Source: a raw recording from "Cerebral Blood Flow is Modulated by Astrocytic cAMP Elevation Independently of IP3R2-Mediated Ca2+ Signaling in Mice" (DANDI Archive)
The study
The authors ask whether a rise in astrocyte cAMP changes blood vessel diameter in mouse cortex, and whether that needs calcium release through the IP3 receptor type 2 (IP3R2). bPAC, a bacterial enzyme that makes cAMP under blue light, is expressed in cortical astrocytes by AAV.

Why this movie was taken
It is one of many recordings comparing IP3R2 knockout with wild-type mice, and light pulses with startle or whisker stimulation; it was not chosen for what it shows. Awake male knockout, 14 weeks, with bPAC; somatosensory cortex from above, one-photon macroscope. Left: fluorescence of a red astrocyte calcium indicator (brighter when calcium rises); vessels are dark, single cells are not resolved. Right: smoothed brightness change from the first 14 s, -20% (black) to +20% (white), mid-grey for none. Blood volume, movement and bleaching also alter brightness; none is corrected. Blue light is on from 14.2 to 15.2 s; the even flash then is light leaking into the camera. Each frame averages 3 raw frames (0.6 s per frame); the clip is an excerpt of 0 to 89.4 s. Scale not recorded; orientation may be rotated or mirrored.

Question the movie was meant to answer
Without IP3R2, do astrocyte calcium fluorescence or the vessels change after the blue-light pulse, and if so when and where?

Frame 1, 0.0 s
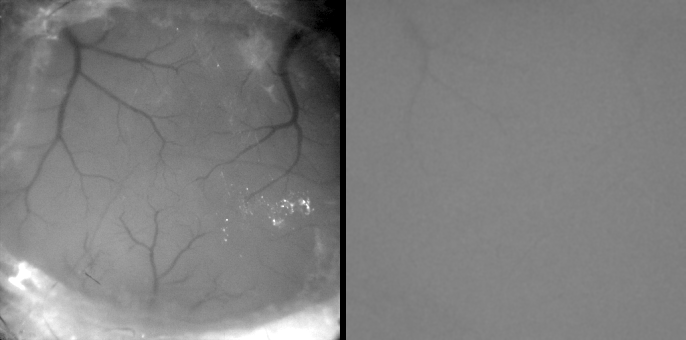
Astrocytes tile this awake mouse's somatosensory cortex and wrap its vessels with endfeet, so they are placed to influence the smooth muscle that sets arteriolar diameter. In wild-type astrocytes, Gq-coupled receptors, for instance those for noradrenaline released on arousal, generate IP3, and IP3R2 releases calcium from the endoplasmic reticulum. This knockout lacks that main release route, although calcium entry across the membrane and other stores remain possible. Blue light will make bPAC convert ATP to cAMP inside astrocytes, probably for longer than the pulse itself, testing whether cAMP can alter calcium or vessel tone without IP3R2.

For now the tissue is near its resting state. The red indicator glows diffusely as the pooled signal of many astrocytes and their fine processes, while haemoglobin in the branching surface vessels absorbs light and leaves them dark. The intense specks beside one branch are perhaps overexpressing cells or autofluorescent debris, and do not by themselves indicate high calcium. The change map is almost uniformly mid-grey, so no regional calcium event is under way; only the large vessel trees show faintly darker, consistent with slightly more blood or a small shift of the brain relative to the baseline average.

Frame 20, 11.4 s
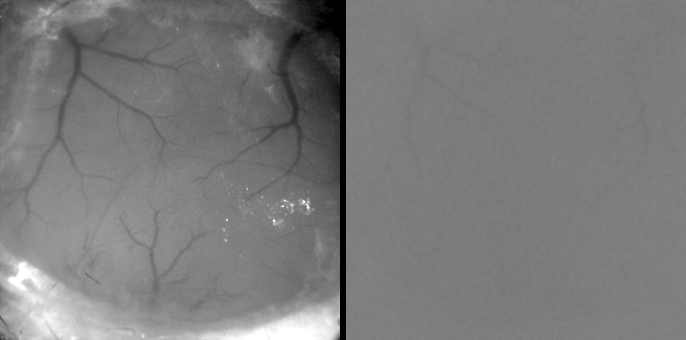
Before any blue light, the cortex drifts through one slow, shallow swing, probably in blood content with some brain movement, rather than astrocyte calcium. All three vessel trees, slightly dark on the change map at the start, fade to neutral by about 3 s, turn slightly bright from 5 to 9 s, then swing back to faintly dark at 10.8 to 11.4 s. Less haemoglobin along a vessel would absorb less of the astrocytes' light, so a brief narrowing or emptying followed by refilling fits. Vessels brighten along their lengths without paired bright and dark edges, which argues against a large sideways shift. However, the upper margin beyond the cortex brightens by about 3% at 7.2 to 7.8 s, more than the tissue does, so a small movement or tilt probably contributes.

In other awake mice, vasomotion falls between 0.05 and 0.25 Hz and comes in bursts (PMC12361817), and this may be the same behaviour. One cycle cannot establish a rhythm. No change in vessel width is clear. The vessels stay within 1% of the tissue and the tissue within about 1.5% of baseline, which sets the spontaneous variation any bPAC response must exceed.

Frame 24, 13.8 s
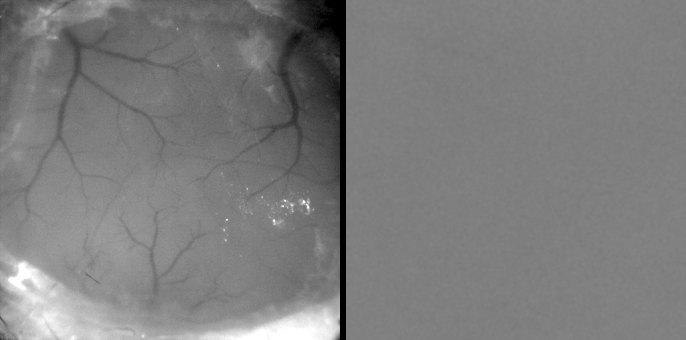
The cortex settles back to its average state just before the light pulse. The large vessel trees, faintly dark at 11.4 s, lose most of that darkening by 12.0 s and stay close to neutral through 13.8 s, with at most a trace left along one upper branch. Blood content in these vessels has therefore probably returned to its mean, and no vessel visibly changes width. The darkening at 11.4 s was brief and slight, so it is weak support for the refilling phase or the slow rhythm suggested earlier.

The astrocyte calcium signal shows no regional rise or fall either. These frames are part of the baseline average, which favours a map near grey, but a strong transient would still stand out. Astrocytes and vessels thus go into the bPAC pulse with no event already under way, so a large change soon afterwards would be hard to blame on one, although spontaneous arousal or movement could still coincide with the light.

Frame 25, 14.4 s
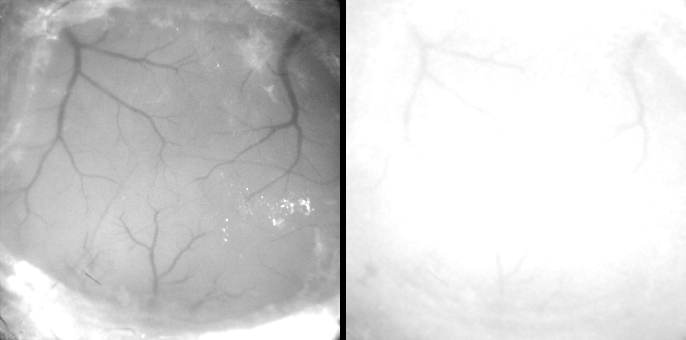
Blue light now reaches the cortex, and in the astrocytes that express it, bPAC should be starting to turn ATP into cAMP. In cultured neurons, a 50 ms flash on bPAC gave cAMP-gated currents that peaked after about 1.2 s and took about 10 s to fall by half (PMC8522238), so cAMP probably outlasts the pulse here, but nothing in this recording reports cAMP directly.

The brightening cannot be read as calcium: it appears within one frame, exceeds +20% across most of the cortex, and adds about 14 to 15% even on the bone-like lower margin, as expected from leaked light, which would hide any modest calcium change. The larger vessels brighten less than the tissue around them. That need not mean dilation, because haemoglobin absorbs blue light strongly and would return less of it to the camera even with blood volume unchanged. The vessels themselves keep the same course and apparent width as at 13.8 s, so no smooth muscle response is visible yet. Astrocyte calcium can be judged again only once the light is off.

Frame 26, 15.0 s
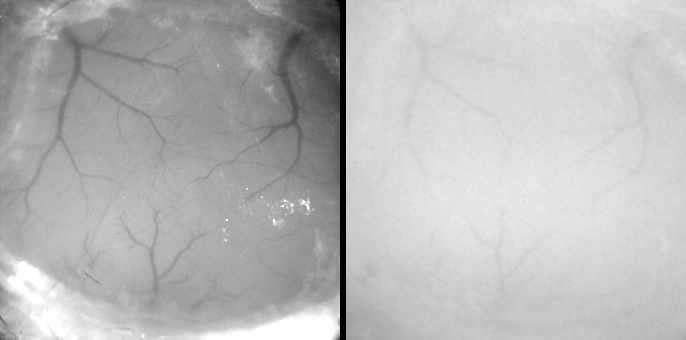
The astrocytes are reaching the end of the pulse, and bPAC has now had most of a second of blue light, so cAMP is probably still accumulating, though nothing here reports it. The brightening has dropped by about a third everywhere at once, from beyond +20% to roughly +13 to 16% over the cortex and from about 15% to 10% on the bone-like margin. Such a proportional, abrupt drop is not astrocytes clearing calcium; it fits light that switches off at 15.2 s, partway through this averaged frame. Any modest calcium change is still hidden beneath the leak.

All three large vessel trees still brighten less than the surrounding tissue, and more of their finer branches now show, mainly because the map is no longer saturated. Haemoglobin absorbing the leaked light still explains this, although a slight rise in blood volume cannot be excluded. The vessels keep their course and apparent width, so the smooth muscle shows no clear dilation or constriction yet.

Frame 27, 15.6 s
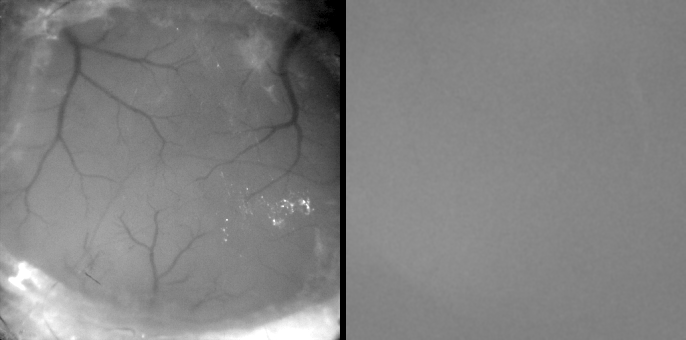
With the blue light off, astrocyte calcium can be judged again, and it shows no large early rise. The brightening of about 15% falls to an average of about 1% above baseline in one frame, which confirms that it was almost all leaked light. The vessel trees nearly vanish from the map at the same step, so their weaker brightening came mostly from haemoglobin absorbing that light; the rise in blood volume left open at 15.0 s now looks unlikely. The vessels keep their width, so smooth muscle has not visibly responded.

The cortex stays a trace brighter than baseline, most in the tissue beside the left part of the lower bony margin, where it reaches about 2%, already above anything that tissue did before the pulse; on the opposite side it is near zero. A small calcium rise is possible. So is an effect on the dye itself, because some red indicators brighten after blue light without any calcium change, with a half-life of about 0.6 to 0.9 s in R-GECO1 (PMC3586699). bPAC probably remains active and cAMP raised, so a slower response could still follow.

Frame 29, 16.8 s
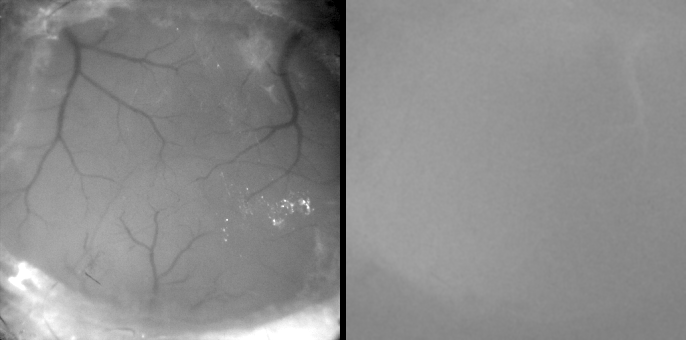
The cortex brightens clearly after the pulse, which is possibly the first astrocyte calcium rise. From the trace at 15.6 s it grows step by step to an average of about 3% at 16.8 s, reaching 4 to 5% in the tissue around the left-hand vessel tree and toward the lower bony margin but only about 2% on the opposite side. This is more than twice the largest spontaneous swing before the pulse. Continued growth for over a second after the light is off argues against leaked light and against a blue-light effect on the indicator, which should be decaying. If this is calcium, it does not need IP3R2; membrane entry or another store could supply it, driven by cAMP or by arousal at the flash. Astrocytes lacking IP3R2 do keep small calcium events (PMC12293227).

The bony margin brightens far less, by 0.5 to 2%, perhaps from scattered cortical light. Blood could contribute. The right-hand trunk emerges slightly brighter than its surroundings, consistent with less haemoglobin there or a slight focus change. The left-hand tree barely stands out from its brightening tissue, so emptying of large vessels explains that side poorly. No vessel clearly changes width.

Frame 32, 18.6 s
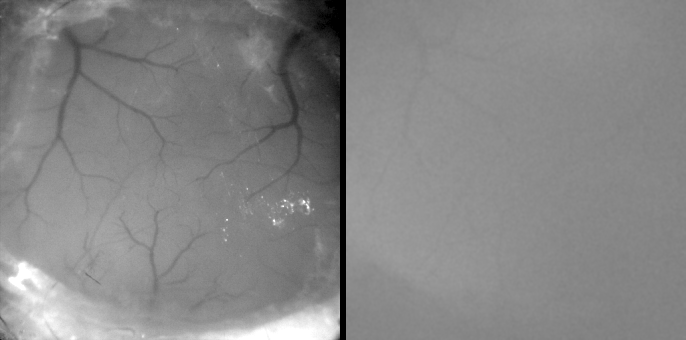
The astrocytes' brightening peaks at about 17.4 s, 2 s after the light went off, and has lost over a third of its height by 18.6 s, while the large vessels turn toward holding more blood. At the peak the tissue averages about 3.6% above baseline and nearly 6% beside the left part of the lower bony margin; by 18.6 s these are about 2% and 4%. The peak is more than twice any spontaneous tissue swing before the pulse, so a calcium rise independent of IP3R2 remains possible.

The right-hand trunk loses most of its extra brightness by 18.0 s, and the left-hand trunk and main branches emerge at 18.6 s slightly darker than the tissue beside them. Had they merely failed to share the astrocytes' brightening, they should have stood out most at its peak; appearing as the tissue dims fits added haemoglobin better, which could also absorb some of the astrocytes' light. Slight dilation or venous filling would do this, but no width change is clear. The vessel change, unlike the tissue rise, is as small as the spontaneous swing before the pulse, so it cannot yet be credited to cAMP or arousal.

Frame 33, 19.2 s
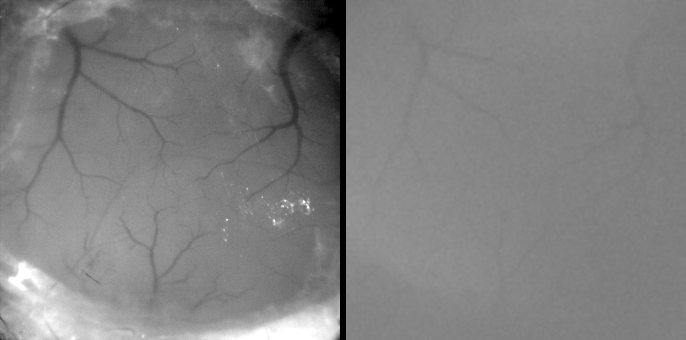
The large vessels are probably filling with more blood, about 4 s after the pulse, and the change now involves all three trees. The left-hand trunk and its branches darken a little further, the right-hand trunk and its medial branches join them, and the lower tree begins to show faintly. This spread along the branches strengthens the added-haemoglobin reading from 18.6 s. Slight smooth muscle relaxation or passive venous filling could cause it, but no vessel visibly widens.

Meanwhile, the tissue loses most of its brightening, falling from an average of about 2% to under 1% above baseline, with 2% left beside the lower bony margin on the left, and its contrast with that margin shrinks. Astrocyte calcium may be falling back, or extra blood in unresolved capillaries may be absorbing more of the indicator's light; both could act together. The vessels are less than 1% darker than the tissue, no more than in the spontaneous swing, so whether the filling continues will be more telling than its present size.

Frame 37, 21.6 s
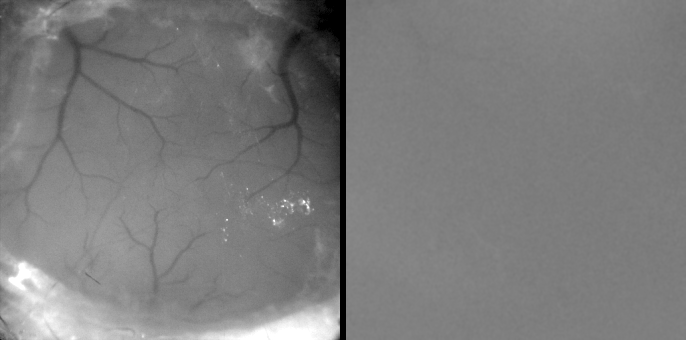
The large vessels give back the extra blood they seemed to hold, so the filling at 19.2 s was brief in all three trees together. They begin to fade at 19.8 s and nearly vanish from the change map by 20.4 s, with only a trace along the left-hand trunk; the lower tree turns minutely bright. No vessel visibly changes width.

The tissue keeps dimming through 21.6 s, ending within about 1% of baseline as its contrast with the lower bony margin disappears. If large-vessel filling had caused the dimming, the tissue should have brightened again as those vessels emptied. That weakens part of the blood explanation from 19.2 s and leaves falling astrocyte calcium, or blood in unresolved capillaries, as likelier causes.

The whole episode lasted about 6 s. Its vessel part stayed within the size of the earlier spontaneous swing, but the tissue rise was two to four times larger than that swing and followed the light directly, so it was probably evoked. cAMP probably remains raised, yet the brightening is gone, so a brief arousal response at the flash remains as plausible as a cAMP effect.

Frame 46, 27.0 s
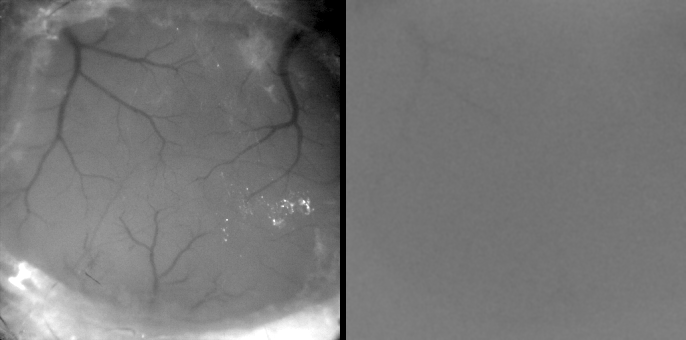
The large vessels may be starting another small filling, while the cortex as a whole slips below its pre-pulse brightness. The lower tree stays minutely bright from 22.8 to about 26 s, joined by the right-hand trunk at 25.2 to 26.4 s, perhaps holding a little less blood, then both fade. The left-hand trunk and its medial branches show a trace of darkening at 26.4 s and are clearer at 27.0 s, as added haemoglobin would make them. Branches of the left-hand tree also average about 2% wider than before the pulse, too little to see by eye, while the other trees do not.

Similar darkening came at 10.8 s, before any light, and at 19.2 s, so another swing after roughly 8 s fits spontaneous slow fluctuation. A late cAMP effect on vessel tone remains possible if the left tree stays dark and wide.

The tissue dims in steps to about 2% below baseline, without a local focus, while the bony margin loses only about 0.5%. Astrocyte calcium falling below rest could do this, but so could blood in unresolved capillaries. Gradual bleaching is less likely, because the tissue showed no such decline in the 14 s before the pulse. No second calcium rise appears, although cAMP is probably still raised.

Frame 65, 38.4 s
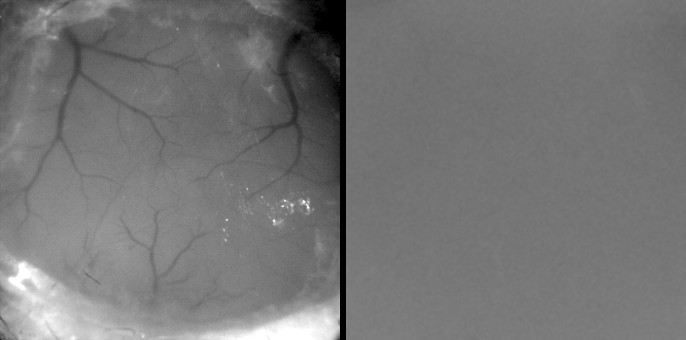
The large vessels rise and fall in blood content together, but the left-hand tree settles slightly on the fuller side. By 28.8 s all three trees have turned faintly brighter than the tissue, as vessels holding less haemoglobin would, so the filling suspected at 27.0 s passed. The left-hand trunk and its medial branches are dark again from about 31 s, most at 37.2 to 37.8 s, and almost neutral by 38.4 s. The right-hand trunk makes the same movements at a higher level: bright until 30 s, neutral to barely dark until 37.8 s, then a trace bright. Left-tree darkening at about 11, 19, 27 and 37 s, the first before any light, suggests slow spontaneous fluctuation of uneven spacing.

Branches of the left-hand tree also average about 3% wider than before the pulse from 30 to 38 s, while the right-hand trunk measures 2 to 3% narrower and the lower tree unchanged. A slight dilation on one side would fit, but so would regional blood shifts or a small tilt, and nothing is visible by eye.

The astrocytes show no second calcium rise. The tissue holds 1 to 2.5% below baseline with no focus, and added capillary blood remains as likely as lower calcium.

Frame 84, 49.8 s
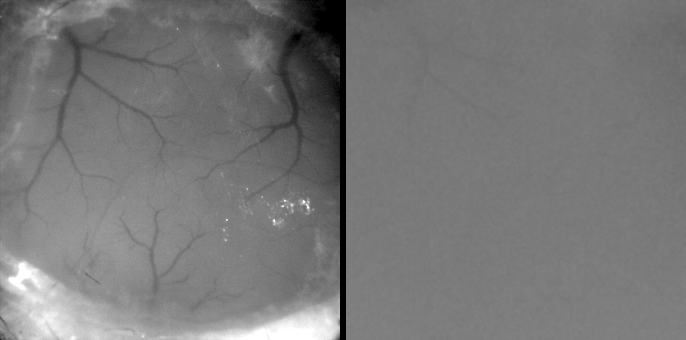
The large vessels keep fluctuating in blood content, and the left-hand tree keeps its bias toward holding more. The left-hand trunk and its medial branches darken faintly at 39.6 to 40.2 s and are neutral by 42.0 s, when the right-hand trunk and lower tree turn a trace bright. The left tree then darkens strongly, by nearly 1% at 43.8 s, with the other trees following faintly; it is weaker at 45.6 s, dark again with the other trees at 48.6 s, and still faintly dark at 49.8 s. Haemoglobin returning after brief emptying would fit, though slight focus changes remain possible.

The tissue brightens a little at 42.0 s and dims at 43.8 to 44.4 s, in step with the vessels. Shared changes in blood volume therefore explain these small shifts more readily than astrocyte calcium does. Branches of the left-hand tree still average 2 to 3% wider than before the pulse, invisible by eye and absent from the other trees. With only one tree affected, tissue still about 1 to 2.5% below baseline and no focal rise, a sustained cAMP response is possible but weakly supported 35 s after the pulse.

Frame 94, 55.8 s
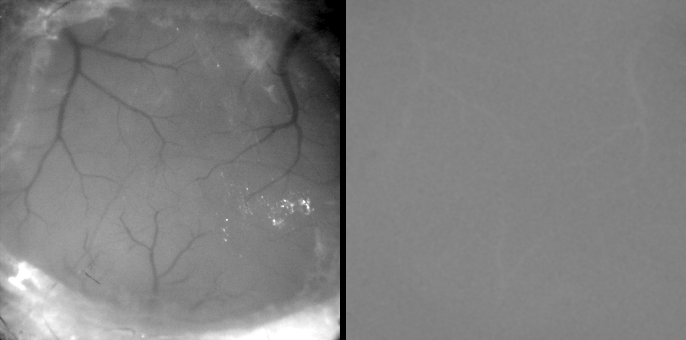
The large vessels swing from holding slightly more blood to holding less. The left-hand trunk and medial branches are darkest at 51.0 to 51.6 s and only partly fade, and at 53.4 s all three trees are dark together. At 54.0 s the left-hand trunk and its lateral branch turn bright while the medial branches on both sides still look slightly dark; the trunk is brightest at 54.6 s, and all three trees are faintly bright at 55.2 to 55.8 s. Less haemoglobin would do this, but the mismatch at 54.0 s suggests that a small brain movement or focus change contributes. No vessel visibly narrows.

The tissue brightens by 2 to 2.5% between 54.0 and 55.8 s, ending slightly above baseline, without a focus. The bony margin follows at about a third of that size. It did much the same during the rise after the pulse, so the margin cannot tell movement from calcium here. A rise shared with clearing vessels suits blood volume or movement better, though a widespread arousal-linked calcium rise is possible. The return to baseline argues against bleaching as the cause of the earlier dimming. Some 40 s after the pulse, this looks more like spontaneous behaviour than a cAMP effect.

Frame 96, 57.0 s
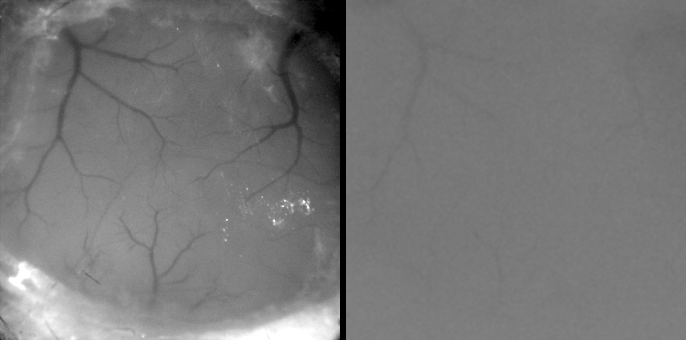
The large vessels flip from holding slightly less blood to probably holding slightly more. All three trees, faintly bright at 55.8 s, are close to neutral by 56.4 s, with only the left-hand trunk beginning to darken. By 57.0 s that trunk and its lateral and medial branches are clearly darker than the tissue, and the right-hand trunk and lower tree follow more faintly. Refilling after the brief emptying would fit, perhaps linked to arousal or fidgeting, but no vessel visibly widens.

The tissue dims by about 2% over the same 1.2 s, ending 1 to 2% below baseline. Extra capillary blood is the simplest cause, since tissue and vessels darken together; falling astrocyte calcium could contribute. The dimming has little focus, and the bony margin again follows at about a third of the size, which does not separate the causes. The patch beyond the right-hand trunk darkens more than the rest, which suits a slight tilt.

So rapid a reversal, over 40 s after the pulse, is hard to credit to cAMP.

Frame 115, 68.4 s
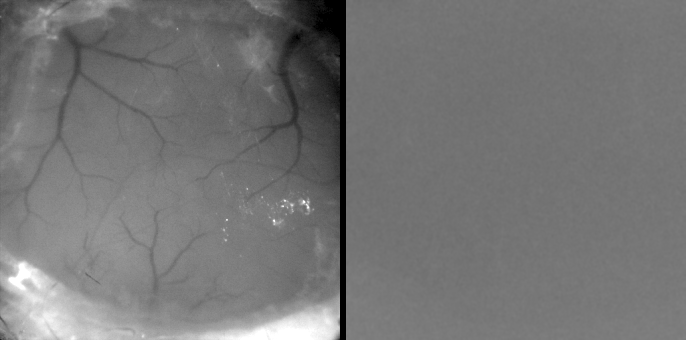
The large vessels give up the small excess of blood they probably held at 57.0 s, so this filling is also temporary. By 58.8 s the lower tree and the right-hand trunk have faded, leaving only the left-hand trunk and its upper branches faintly dark. That trace lingers through 64.8 s and is nearly gone by 66.0 to 66.6 s; all three trees then darken briefly at 67.2 to 67.8 s before turning neutral or minutely bright at 68.4 s. Slow draining of a large trunk could explain the lingering, but so could a slight residual tilt or focus offset on that side. No vessel visibly changes width, and the left-hand tree is now only about 1% wider than before the pulse, so any late widening there has mostly reversed.

The tissue stays roughly 1 to 2% below baseline, slightly brighter at 66.6 s and dimmer at 67.8 to 68.4 s in step with the vessels, with no focal astrocyte calcium rise. More than 50 s after the pulse, the vessels are back near their pre-pulse state, giving no sign of a delayed cAMP effect still in progress.

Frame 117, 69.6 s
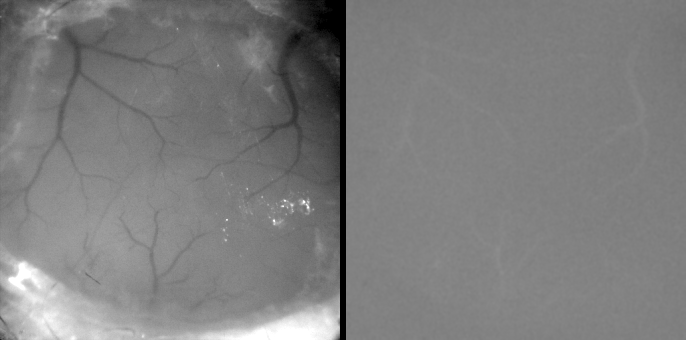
The large vessels briefly hold less blood again, or shift slightly in focus, as the cortex makes another fast swing. All three trees, neutral at 68.4 s, stand out faintly bright along their trunks and branches by 69.0 s, as less haemoglobin would make them. By 69.6 s the left and lower trees are starting to fade into the tissue, while the right-hand trunk stays clearest. No vessel visibly narrows.

The tissue brightens with them but peaks later, rising about 1% by 69.0 s and another 1 to 1.5% by 69.6 s, to roughly baseline. It has no focus. Vessels clearing just ahead of the tissue suits blood leaving first the trunks and then the capillaries, or movement, better than astrocyte calcium alone, although a widespread arousal-linked rise could contribute. In other awake mice, blood alone shifts the apparent brightness of a calcium-insensitive protein by about 1% at the onset of running (PMC12119086).

The swing resembles the one at 54.6 to 55.8 s, and the vessel brightenings at 28.8, 42.0, 55.2 and 69.0 s are 13 to 14 s apart. Such spacing, some 54 s after the pulse, favours a recurring spontaneous process over delayed cAMP action, and again argues against bleaching as the cause of the low tissue signal.

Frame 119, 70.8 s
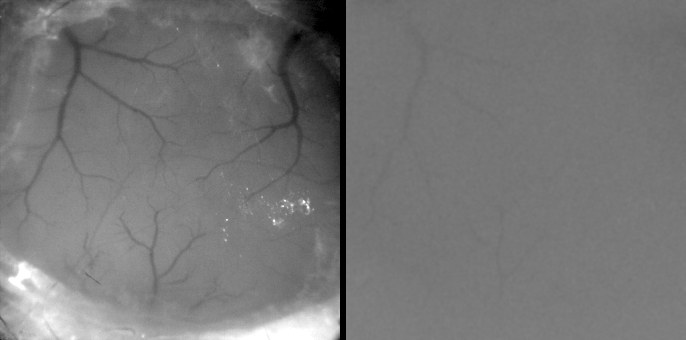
The large vessels complete the swing that began at 69.0 s, going from apparently less haemoglobin to slightly more within 1.2 s. By 70.2 s the left and lower trees are neutral, with only a trace of brightness on the right-hand trunk. By 70.8 s the left-hand trunk, its lateral and medial branches and the lower tree are faintly dark, while the right-hand tree is near neutral. Refilling after a brief emptying could do this, but no vessel widens. Fine branches also look a little crisper, so refocusing as the brain moves may account for much of it.

The tissue dims by about 2% over the same interval, back to 1 to 2% below baseline and without a focus. So broad and quick a fall suits movement or shared blood volume better than astrocytes clearing calcium. The sequence repeats that of 55.8 to 57.0 s, which suggests recurrent fidgeting or arousal rather than lingering cAMP.

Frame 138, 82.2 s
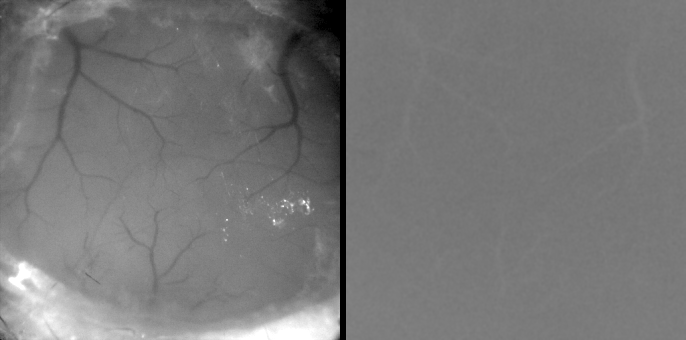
The large vessels stay near their resting blood content for about 10 s, then brighten from 81.0 s, as vessels holding less haemoglobin would. Before that, the left and lower trees are neutral by 72.6 s, and the left-hand trunk and its medial branches darken slightly at 73.8 to 74.4 s and at 78.6 s, within the usual flicker. The left-hand trunk leads at 81.0 to 81.6 s together with the upper margin beyond the cortex, and by 82.2 s all three trees are bright, with the right-hand trunk and its medial branch clearest. The early involvement of the margin suggests that a small movement accounts for part of this. No vessel visibly narrows.

The tissue stays 1 to 2% below baseline with no focal rise, so the astrocytes show no calcium response accompanying the vessel change. At 69.0 s the vessels also brightened before the tissue peaked, so this may be the start of a similar swing. It comes about 13 to 14 s after the last, as the swings at 55 and 69 s did, which suggests a recurring process such as arousal, fidgeting or slow vasomotion; a vascular effect of cAMP 67 s after the pulse remains unsupported.

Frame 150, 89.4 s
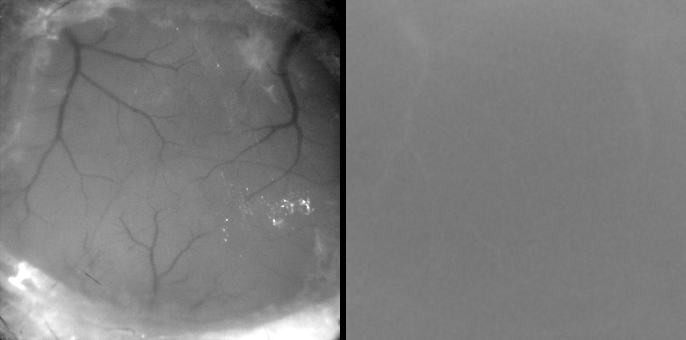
The large vessels finish another brief swing, brightest at 82.8 s, and the recording ends with no sustained change in them. The left and lower trees fade by 83.4 s, when the right-hand trunk is still bright and the tissue rises by at most 1%. By 84.6 s the right tree is neutral and the left-hand trunk is faintly dark. This resembles the swings near 55 and 69 s with a weaker tissue part, and the vessels then stay near neutral until 88.8 s.

At 89.4 s the upper margin, both sides and the left-hand trunk brighten while the central cortex changes little. The margin beyond the cortex brightens most, as it did at 7.2 s before any light, so head or brain movement probably explains this better than astrocyte calcium, though the clip ends before it resolves.

The clearest candidate for a light response in this knockout remains the tissue rise that peaked near 17.4 s, at 3.6% on average and nearly 6% locally, and was gone by 21.6 s. It could be IP3R2-independent calcium or arousal at the flash. No vessel visibly changed width. The left-hand tree averaged 2 to 3% wider from about 21 to 52 s, but the other trees did not, so a dilation caused by cAMP is not established.

